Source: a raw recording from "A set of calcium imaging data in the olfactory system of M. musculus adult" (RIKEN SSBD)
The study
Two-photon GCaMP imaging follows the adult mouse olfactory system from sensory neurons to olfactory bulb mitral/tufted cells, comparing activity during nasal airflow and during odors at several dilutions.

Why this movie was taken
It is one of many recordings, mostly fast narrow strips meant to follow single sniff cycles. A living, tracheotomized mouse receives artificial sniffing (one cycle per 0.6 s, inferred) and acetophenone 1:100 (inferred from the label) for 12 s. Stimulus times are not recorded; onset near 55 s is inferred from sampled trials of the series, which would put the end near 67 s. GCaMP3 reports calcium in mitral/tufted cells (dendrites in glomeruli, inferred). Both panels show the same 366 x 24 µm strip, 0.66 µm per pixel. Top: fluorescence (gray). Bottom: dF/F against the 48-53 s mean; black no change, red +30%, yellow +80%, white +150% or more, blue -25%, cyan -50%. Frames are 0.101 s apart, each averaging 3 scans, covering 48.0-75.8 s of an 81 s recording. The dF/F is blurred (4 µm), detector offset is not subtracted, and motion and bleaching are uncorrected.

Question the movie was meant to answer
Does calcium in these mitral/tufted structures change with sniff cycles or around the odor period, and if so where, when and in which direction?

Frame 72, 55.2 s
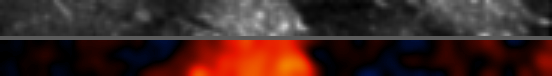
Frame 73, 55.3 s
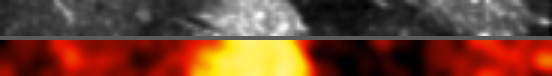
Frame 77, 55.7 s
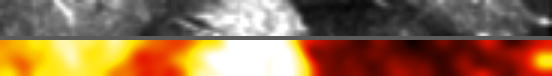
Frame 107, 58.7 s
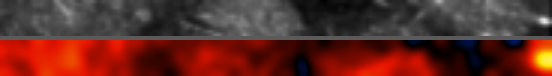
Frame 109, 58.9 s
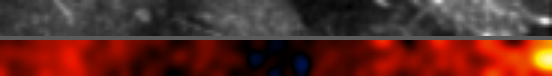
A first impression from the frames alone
The strongest burst turns into long suppression that also erases the tuft's slow spontaneous swings. The tuft passes the display ceiling (150%) by 55.5 s, crosses below baseline at 58.9-59.3 s while odor is probably still present, and stays about 20-25% low until at least 73 s. Before odor it swung slowly by roughly +13/-14%. During the plateau both those swings and any clear sniff ripple are gone. That looks like silencing or an indicator floor, more than a lower gain. Strong early adaptation of the sensory axons is the likeliest cause, but this is inference; sustained presynaptic or periglomerular inhibition also fits.

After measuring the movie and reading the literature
Strongest-responding odor glomerulus falls quiet while odor continues
In all four trials, the one glomerulus that responded most strongly to a smell burst for about four seconds, then dropped below its resting level and lost most of its own fluctuations for over ten seconds, although its neighbours kept responding.

What cannot be tested comes first: these movies hold no sensory-input signal, drug, spikes or other dilution, so the cause is inferred, and silence versus low gain is unresolved.

In this strip of mouse olfactory bulb, acetophenone drives several glomeruli. The middle one responds most, then turns off. In 4 of 4 trials its mitral/tufted dendrites exceed the display ceiling, cross below resting fluorescence about four seconds later (59.0-59.7 s), and stay low until about 73 s, while three neighbouring structures remain above baseline until odor end. All trials are of one glomerulus in one animal, with one odor and dilution.

The drop is 17-28% in dF/F, or 36% above black level in the main trial. The final level is similar between trials (CV 1.5%, against 6-8% before), though other regions have CVs of 2-4%, so this is reproducible rather than exceptional. Slow swings fall from 7-13% to 1-2% of the mean; every matched pre-odor window exceeds every plateau window, most narrowly 3.7% against 2.7%. An equally dim neighbour keeps its fluctuations, so dimness does not explain the loss. Averaging and blur act alike on all windows; lateral shifts are subpixel. Axial shift is argued against only by neighbours behaving differently. The 0-48 s part of the recording is not available.

The first reader's claim needs two corrections. The sniff ripple is not gone: 0.9-1.7% remains, but with the right neighbour's phase rather than the tuft's own, so spill-over is likely. And 'more than a lower gain' is not established: fluctuation relative to remaining signal falls 4-8x if the floor is black level, but only 1.2-2.1x if it lies just below the plateau. In favour of silence, the tuft's further fall at odor end is matched by adjacent dark tissue, so the tuft may already be at its lowest.

Reduced excitatory drive is my favoured cause (0.5). The nearest paper that I opened (PMC8059884) shows strong odors giving adapting glutamate input, with M/T suppression accompanied by suppressed glutamate. PMC4585128 also favours the periphery; PMC8474650 counts against it. Inhibition and refractoriness remain open. What is left as new is small: the loss of swings at a similar low level in one glomerulus. The source paper was not available.

One lead: when rhythm returns after 73 s, its phase relative to the right neighbour is shifted by about 123-164 degrees in 4 of 4 trials, outside all 24 overlapping pre-odor windows. With five cycles per trial, a weak ripple and a wandering pre-odor phase, it remains a lead.

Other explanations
1. Sustained presynaptic, periglomerular or granule inhibition. FOR: neighbours stay active and the level is held low; M/T output can adapt while input is stable (PMC8474650). AGAINST: suppression outlasts odor by about 6 s, when neighbours are at or below baseline. Untested. 0.28 as main cause.
2. Intrinsic after-hyperpolarisation or refractory state. FOR: the strongest burst precedes the suppression; mitral cells have long refractory periods after bursts in rat (PMC4254087). AGAINST: the plateau is flat for over 10 s. Untested. 0.17.
3. Lower gain rather than silence. FOR: floor-referenced fractional SD hardly changes. AGAINST: neighbour-phase ripple; background-matched offset step. 0.35.
4. Focus, motion, bleaching. AGAINST: neighbours differ in sign, shifts subpixel, baseline returns in each trial. Lateral shift was measured; axial shift cannot be measured directly in one plane. Under 0.05.
5. Detector floor. AGAINST: the gap is far darker (0.03-0.05 vs 0.14-0.16). Under 0.02.
6. Processing. Averaging 3 scans, blur and 8-bit gray act equally on all windows and neighbours keep their fluctuations, so they cannot create the loss. Offset not subtracted makes dF/F too small, not too large. The dF/F baseline (48-53 s) is a short excerpt; earlier recording (0-48 s) is unavailable, so whether it was itself typical is unknown. Under 0.03 for the drop itself.

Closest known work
NEAREST OPENED: PMC8059884 (passages), glutamate and calcium imaging on M/T tufts. Same: higher concentration gives strongly adapting responses; biphasic excitation and suppression in 3.5% of glomerulus-odor pairs; M/T suppression with glutamate below baseline. Differs: 2-4 s odors; no fluctuation-variance or common-level measurement in the passages read. Left as new: loss of slow swings and a similar final level, in one glomerulus.
PMC5719977 (passages): mitral responses to 40 s odor halve by 15 s; below-baseline level not seen in passages read.
PMC8474650 (passages): M/T output adapts more than input over repeated pulses; some turn to suppression. Counts against a purely peripheral cause.
PMC4585128 (passages): 30 s odor reduces later responses while nerve-evoked ones are unchanged; favours peripheral adaptation.
PMC4672005 (passages): M/T spike adaptation over sniffs.
PMC4254087 (passages): post-burst refractoriness; reports no mixed excitation-inhibition odor sequences in mitral cells, unlike here.
PMC6597857 (passages): detecting suppression with GCaMP depends on baseline activity.
PMC11908152 (passages): excitation drives suppression in other glomeruli.
PMC7335155 (passages): axonal antagonism; not the same.
PMC6666444 (Lecoq 2009): tried, not available; known only by citation; probably the closest mechanistic precedent.

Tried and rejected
- Detector floor and display scaling: rejected.
- Lateral drift, bleaching: rejected.
- 'Sniff ripple gone': wrong; 0.9-1.7% remains, with the neighbour's phase.
- 'More than a lower gain': not established; depends on the assumed floor.
- 'Unusually exact final level': weakened; other regions have CV 2-4%, and matched-window pre-odor CV is 6.0% rather than 8.3%.
- 'Slow-variance loss unique to this tuft': only partly. The right glomerulus's percentage also falls (3.2-7.5% to 1.7-3.0%) and the far-right one's halves, but mainly because their mean rises; absolute SD does not collapse as in the middle tuft.
- 'Not yet at floor because it drops again at odor end': weakened; the gap drops as much.
- Slow swings shared with the right glomerulus: no consistent sign.
- True burst peak: lost to saturation. First script failed on an import.

